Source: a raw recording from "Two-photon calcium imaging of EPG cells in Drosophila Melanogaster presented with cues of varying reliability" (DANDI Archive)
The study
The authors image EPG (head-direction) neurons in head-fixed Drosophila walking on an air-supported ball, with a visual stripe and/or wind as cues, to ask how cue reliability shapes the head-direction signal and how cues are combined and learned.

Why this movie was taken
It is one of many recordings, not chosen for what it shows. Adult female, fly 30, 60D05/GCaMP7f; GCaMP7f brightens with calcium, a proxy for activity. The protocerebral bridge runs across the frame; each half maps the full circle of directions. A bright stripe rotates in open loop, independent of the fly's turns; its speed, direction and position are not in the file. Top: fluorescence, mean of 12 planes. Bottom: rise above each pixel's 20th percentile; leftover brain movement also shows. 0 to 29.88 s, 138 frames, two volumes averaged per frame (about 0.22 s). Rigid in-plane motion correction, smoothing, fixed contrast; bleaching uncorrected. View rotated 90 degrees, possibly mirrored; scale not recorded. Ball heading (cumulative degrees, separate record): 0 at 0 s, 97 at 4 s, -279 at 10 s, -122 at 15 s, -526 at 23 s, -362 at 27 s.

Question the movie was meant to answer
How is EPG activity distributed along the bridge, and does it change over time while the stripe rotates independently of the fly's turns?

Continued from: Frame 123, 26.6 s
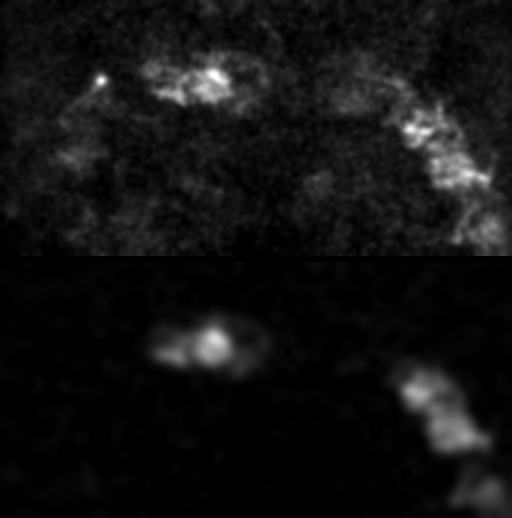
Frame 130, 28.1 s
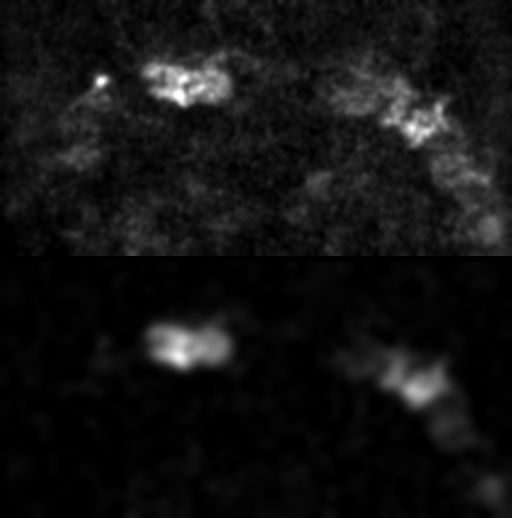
The EPG bump advances to the next wedges without a step back, slowly at first and then faster. Until 27.5 s, two neighbours share the activity in each half. From 27.7 s, the outer region of the brighter half loses calcium quickly and more medial regions join. In the partner half, the flank nearest the midline fades and the outer neighbour overtakes the inner one by 27.9 s. This late recruitment of new wedges as the trailing one falls fits the drive overcoming recurrent excitation, with inhibition clearing the old site.

The medial regions joined at about 16.2 s in the second lap and 27.9 s now, so the rhythm of 11 to 12 s holds. The step back at 4.6 s has been absent from this stage in both later laps. The ball was turning against the bump's direction then, but with it or hardly at all at this stage since, so a passing turn through PEN neurons may have caused that slip. The ball's 164-degree turn from 23 to 27 s has the sign that should help the bump along, so it does not by itself separate turning from stripe input.

The patch beyond the outer region is now dimming, later than that region, so it may belong to the same neurons.

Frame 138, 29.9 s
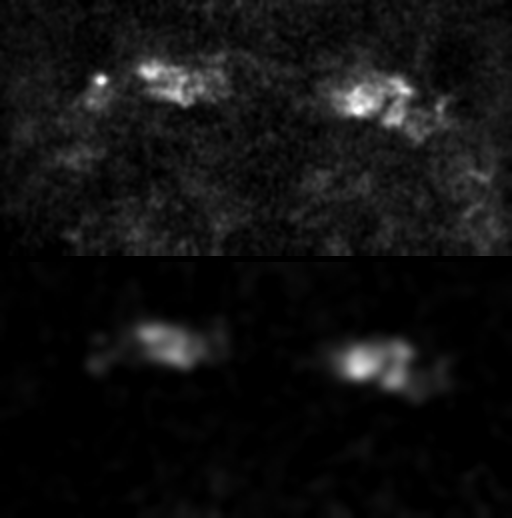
The EPG bump ends the recording still advancing through its third circuit, after one brief slip. Its copies barely move until 28.4 s, and at 28.6 s the trailing flanks in both halves brighten for a single time point, a slip of about 10 degrees. From 28.8 s the medial region of the earlier-brighter half gains calcium quickly, leading by about 29.4 s as the outer neighbours fade in turn. In the partner half, the inner neighbour drains more slowly, and a faint patch appears from 29.0 s within the weak stretch leading to the outer end. Recruitment ahead of clearance again fits an asymmetric drive, with inhibition silencing the wedges behind.

This medial region took the lead at about 6.5, 18.0 and 29.4 s, so the roughly 11.5 s rhythm holds over nearly two and a half circuits. If the stripe paces the bump through ring neurons, it should rotate at about 31 degrees per second, which the missing stripe record could test. Self-motion through PEN neurons may add the irregular hesitations.

A small pull back of similar size occurred at this stage at 16.8 s, so a property of these wedges remains possible. The ball record ends at 27 s, so a turn cannot be checked here.

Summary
EPG neurons hold the fly's heading as one bump of activity on the ellipsoid-body ring, which their axons copy into both halves of the bridge. From other work, recurrent excitation and shared inhibition keep the bump compact, PEN neurons shift it with turning, and ring neurons tie it to visual cues [PMC9477501]. Here the pattern at 0 s was mostly brain movement. Calcium became a matched pair of peaks by 1.3 s after a brief opposite shift, and held until 2.4 s. From 2.8 s both copies moved the same way along the bridge at about 31 degrees per second on average, with short steps back at 4.1 to 4.8, 6.8 to 7.4, 18.3 to 19.0 and 21.6 to 22.2 s, and slighter ones near 16.8 and 28.6 s. The bump crossed the map's seam at about 10.5 to 13.5 s and 23.3 to 25.3 s, and was in its third lap at 29.9 s. Matching stages recurred about every 11 to 12 s. Over each of the first two laps the ball turned a net 240 degrees or so in the direction that moved this fly's bump backward in closed loop. The stripe is therefore the likelier pacemaker, probably through ring neurons, with turning perhaps adding hesitations.

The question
The movie answers the descriptive question clearly. EPG activity occupies one limited stretch in each half, usually two or three neighbouring glomerular regions, and it changes continually. At 8.1 s a medial peak in one half pairs with a peak next to the outer end of the other; at 15.5 s the pair spans an outer region and its neighbour in one half and lies outward of the midline in the other; at 22.7 s the partner peak is at the bridge's end. At 29.9 s the pair again resembles the arrangement near 6.5 and 17.9 s. The movie only partly shows why the bump moves. It kept its direction through ball turns of both signs, and against turns of up to 123 degrees per second. In other open-loop recordings from this fly and two more flies, activity cycles about every 1.9 s despite different turning, as an imposed stimulus would produce. Without the stripe record, visual control remains an inference.

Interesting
1. The bump moves unevenly, with holds, steps back and quick handovers. All the slips that overlap the ball record fall while the ball was turning against the bump's direction, although it was nearly still for the one near 22 s. The 7.0 to 8.1 s wobble recurred at 18.3 to 19.6 s, but so did fast opposing turns, so wedge-dependent visual coupling and PEN drive are not separated. Confidence is moderate that the wobbles are real, because both halves reverse together, and low on cause. Align bump velocity with full stripe and ball records over many laps, then silence PEN neurons.

2. The second seam crossing started late, after a stall at about 22 s, but recovered quickly, and the medial peak drained before the outer end lit up. The ball was almost still during the catch-up. Recurrent dynamics may hold a heading until the drive overcomes it. Confidence is low, from two crossings. Vary stripe speed and compare with ellipsoid-body imaging, which has no seam.

3. Peak brightness depends on bump position: one outer region outshines its midline partner, yet the halves look similar at other stages. Cell number is a likely contributor, since the connectome has two EPG neurons in each of the two innermost glomeruli and four in the eighth [PMC9477501]; labelling, depth or wedge-specific drive may add to it. Confidence is high in the pattern, low in its cause. Co-express a calcium-insensitive red marker and check other flies.

